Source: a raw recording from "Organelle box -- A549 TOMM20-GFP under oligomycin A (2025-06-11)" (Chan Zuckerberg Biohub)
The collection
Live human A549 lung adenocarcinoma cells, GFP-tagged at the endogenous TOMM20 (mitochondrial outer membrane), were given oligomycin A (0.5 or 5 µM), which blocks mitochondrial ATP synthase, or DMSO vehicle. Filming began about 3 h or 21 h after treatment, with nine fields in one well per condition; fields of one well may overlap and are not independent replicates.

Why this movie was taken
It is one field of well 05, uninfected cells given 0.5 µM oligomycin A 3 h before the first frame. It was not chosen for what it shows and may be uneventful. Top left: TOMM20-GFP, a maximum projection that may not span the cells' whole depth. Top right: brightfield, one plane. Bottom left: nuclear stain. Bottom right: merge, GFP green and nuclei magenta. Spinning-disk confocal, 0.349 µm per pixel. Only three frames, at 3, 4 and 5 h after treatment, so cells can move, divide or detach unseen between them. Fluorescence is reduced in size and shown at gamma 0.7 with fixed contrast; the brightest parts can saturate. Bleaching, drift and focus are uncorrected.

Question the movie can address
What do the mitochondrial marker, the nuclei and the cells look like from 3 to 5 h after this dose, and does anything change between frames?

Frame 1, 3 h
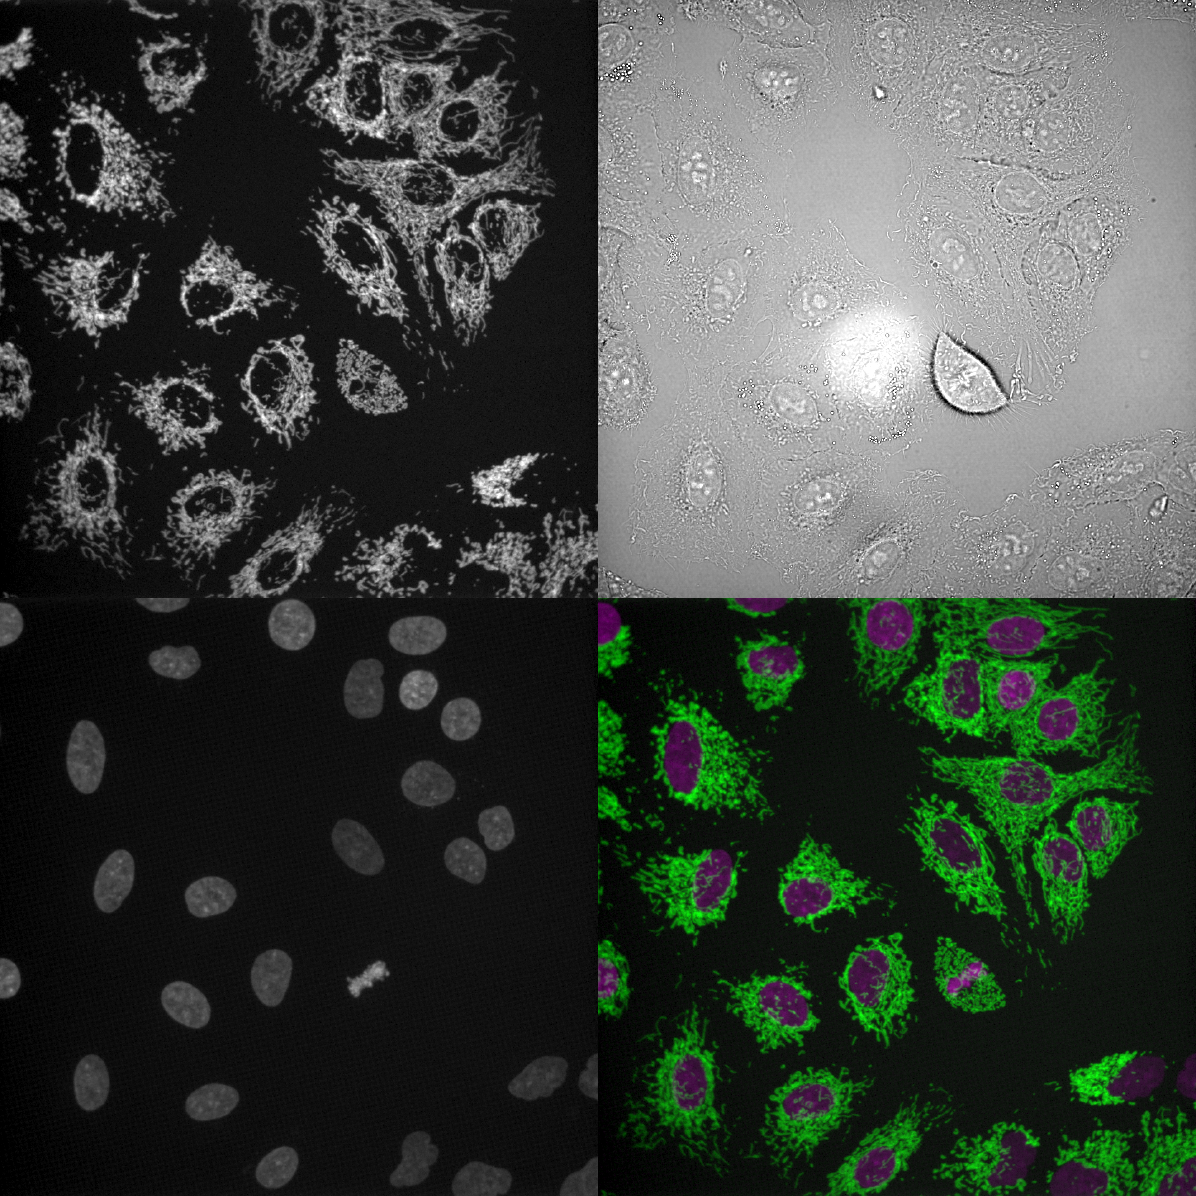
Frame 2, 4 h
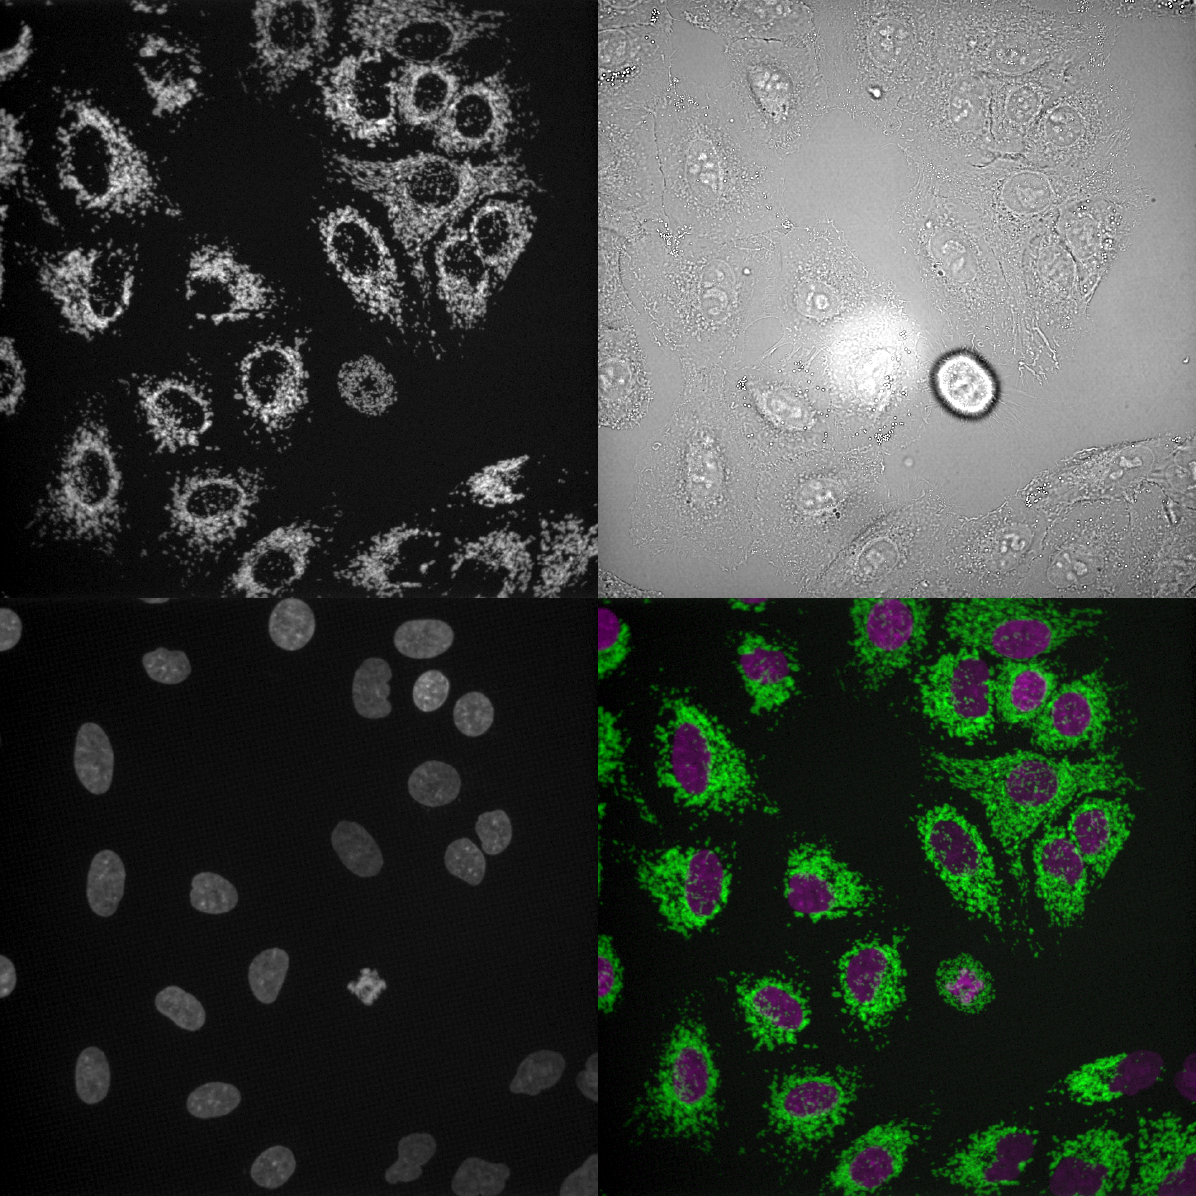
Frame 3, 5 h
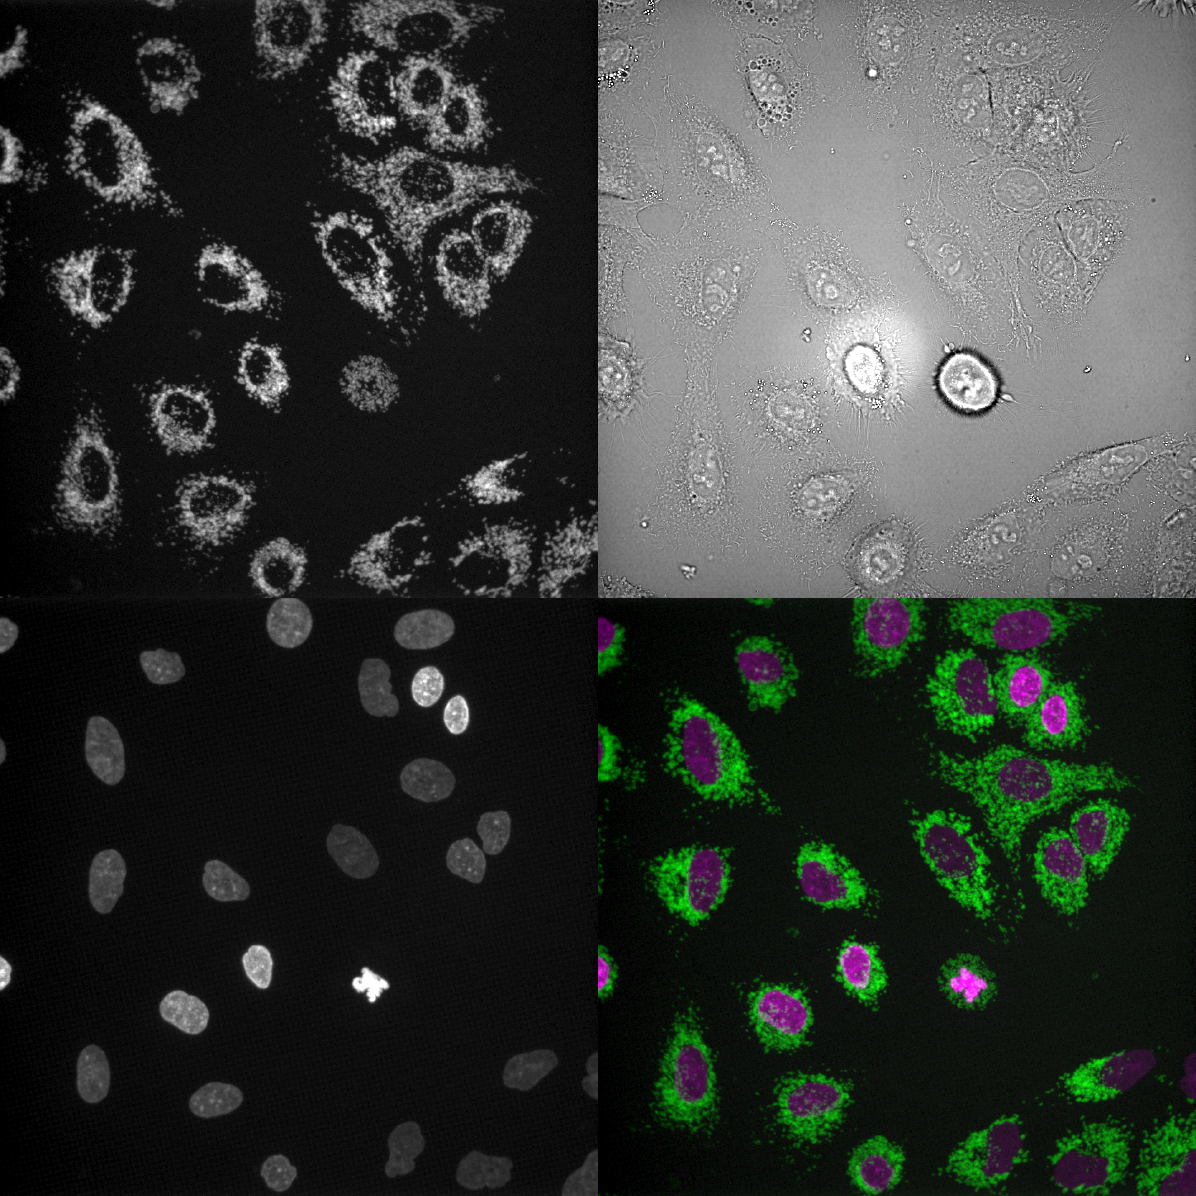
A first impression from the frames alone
Late and field-wide loss of mitochondrial tubules within the first filmed hour. Seen: after about 3 h in oligomycin the crowded cells still hold long tubules, but one hour later these and nearly all other interphase cells contain short rods and dots. They do not recover by 5 h. The notes report about a third more free ends here against about a tenth in vehicle. Established: oligomycin stress can shift the balance toward fission through OPA1 cleavage or AMPK-MFF. Inference: the delay followed by a shared change suggests a threshold, either slow energy decline or drug-sensitised cells pushed over by the first light exposure. Because the change coincides with the start of filming, the two cannot be separated here.

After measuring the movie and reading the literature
Mitochondria shorten when filming starts, drug role unproven
In a low-dose oligomycin field, about seven in ten measured cells had more broken-up mitochondria one hour after filming began, but untreated cells shifted the same way by a smaller amount, and cell-by-cell comparison did not prove that the drug made it worse.

The cause cannot be assigned here. That needs unfilmed treated wells, varied light and replicate wells, none available. The drug-against-vehicle test that could be run did not prove a drug effect: per-cell change in free mitochondrial ends differs from vehicle with p between 0.17 and 0.27 for the two fields of this well.

The shortening itself is real. Long tubules in frame 1 give way to rods and dots in frame 2. Free ends rise in 17 of 24 matched cells, and in 14 of 20 that did not shrink; a second score falls in 18 of 25. That is about seven in ten, not the 'almost all' seen by eye. In sparse regions the long-object share falls from 0.36 to 0.11, but only from 0.42 to 0.36 at the strictest threshold. Simulated blur and dimming do not reproduce it. A maximum projection of limited depth could clip tubules; the non-shrinking cells argue against that, but without raw stacks it is not excluded.

The change is not confined to the drug. Free ends rise in 16 of 21 cells in 3 h vehicle and 20 of 31 in 21 h vehicle, though only 7 of 17 non-shrinking cells in the latter, and the second score shows no fall in 3 h vehicle (12 of 23). Cells given 0.5 uM for 21 h still show many tubules when first filmed, then shorten in 22 of 29, no differently from 21 h vehicle (p=0.70, 0 of 12 settings). Stricter thresholds suggest they start slightly shorter than vehicle.

Some evidence leaves room for the drug. Median rises are +29% and +18% here against +9% and +12% in vehicle; non-shrinking cells exceed 21 h vehicle (p=0.011, 0.013) but not 3 h vehicle. The main field's fall exceeds 3 h vehicle in 12 of 12 settings, 21 h vehicle in 6 of 12, and the second field exceeds 3 h vehicle in 4 of 12.

I therefore put a joint cause at about 40%, filming or handling alone at 35%, delayed drug alone at 15%, and measurement or projection at 10%. A threshold is untestable with hourly frames; ATP, OPA1 and AMPK were not measured.

The record has no paper. The nearest result opened, PMC11089353, already reports oligomycin alone fragmenting fibroblast mitochondria at 6 h after L-OPA1 cleavage at 4 h. Imaging-induced mitochondrial shape change is also known (PMC11853634). What would be new is their combination, which these fields do not establish. The practical message is a caution: frames after the first should not be read as drug effect alone.

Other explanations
1. Filming or handling alone, about 35%. For: vehicle fields shift too and per-cell drug-vehicle differences are not significant. Against: medians are larger in the two 0.5 uM 3 h fields (+29%, +18% against +9%, +12%), and the line-opening score does not fall in DMSO 3 h. Light is not separated from handling.
2. Delayed oligomycin action alone, about 15%. For: oligomycin alone cleaves L-OPA1 at 4 h and fragments fibroblast mitochondria at 6 h; 5 uM looks short at frame 1 (0.17 against 0.21 in vehicle, intervals overlap). Against: vehicle also shifts, and 0.5 uM cells at 21 h still have many tubules when first filmed, which would need recovery.
3. Focus, projection depth, density or segmentation, about 10%. For: no raw stacks; size depends on threshold. Against: blur moves free ends the other way, and the rise survives in non-shrinking cells.
4. A sharp threshold: untestable with hourly frames.

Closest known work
Nearest, PMC11089353 (opened): in human fibroblasts oligomycin alone fragments mitochondria at 6 h, less than with antimycin or rotenone, and cleaves L-OPA1 at 4 h. Same: delayed fragmentation. Differs: fibroblasts, 4 ug/ml, MitoTracker. Left as new: only whether filming and low-dose oligomycin combine, which is not shown here.
PMC11853634 (opened in part): excitation causes a mitochondrial shape phenotype in fission-restricted fibroblasts, including on spinning disk. Differs: pearl-necklace shape, red dyes only, no oligomycin.
PMC5346411 (opened in part): membrane-potential threshold for fragmentation through DRP1 and OMA1. Differs: depolarisation, whereas oligomycin alone hyperpolarised in PMC11089353.
PMC6277708 (abstract only): blue light raises fission in retinal cells over up to 12 h. Differs: continuous light, no oligomycin.
PMC11468280 (opened in part): Hoechst dose and light limits; no mitochondrial shape passage seen.

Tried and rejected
My first draft said nearly every cell and put the joint cause at 55%; counts (17 of 24, 18 of 25) and the drug-vehicle test made me narrow both. Whole-field component length moved little. The line-opening score is unreliable at frame 3 because it rises in shrunken cells. Defocus and dimming were rejected by simulation. Possible hyperfusion at frame 1 (0.36 and 0.31 against 0.21) is not claimed: intervals overlap, it vanishes at stricter thresholds, and per-cell frame-1 ends do not differ from vehicle (p=0.11 to 0.44). Many measures and 12 settings were tried without multiple-test correction. Two other well 05 fields and both 5 uM 21 h fields were not opened.

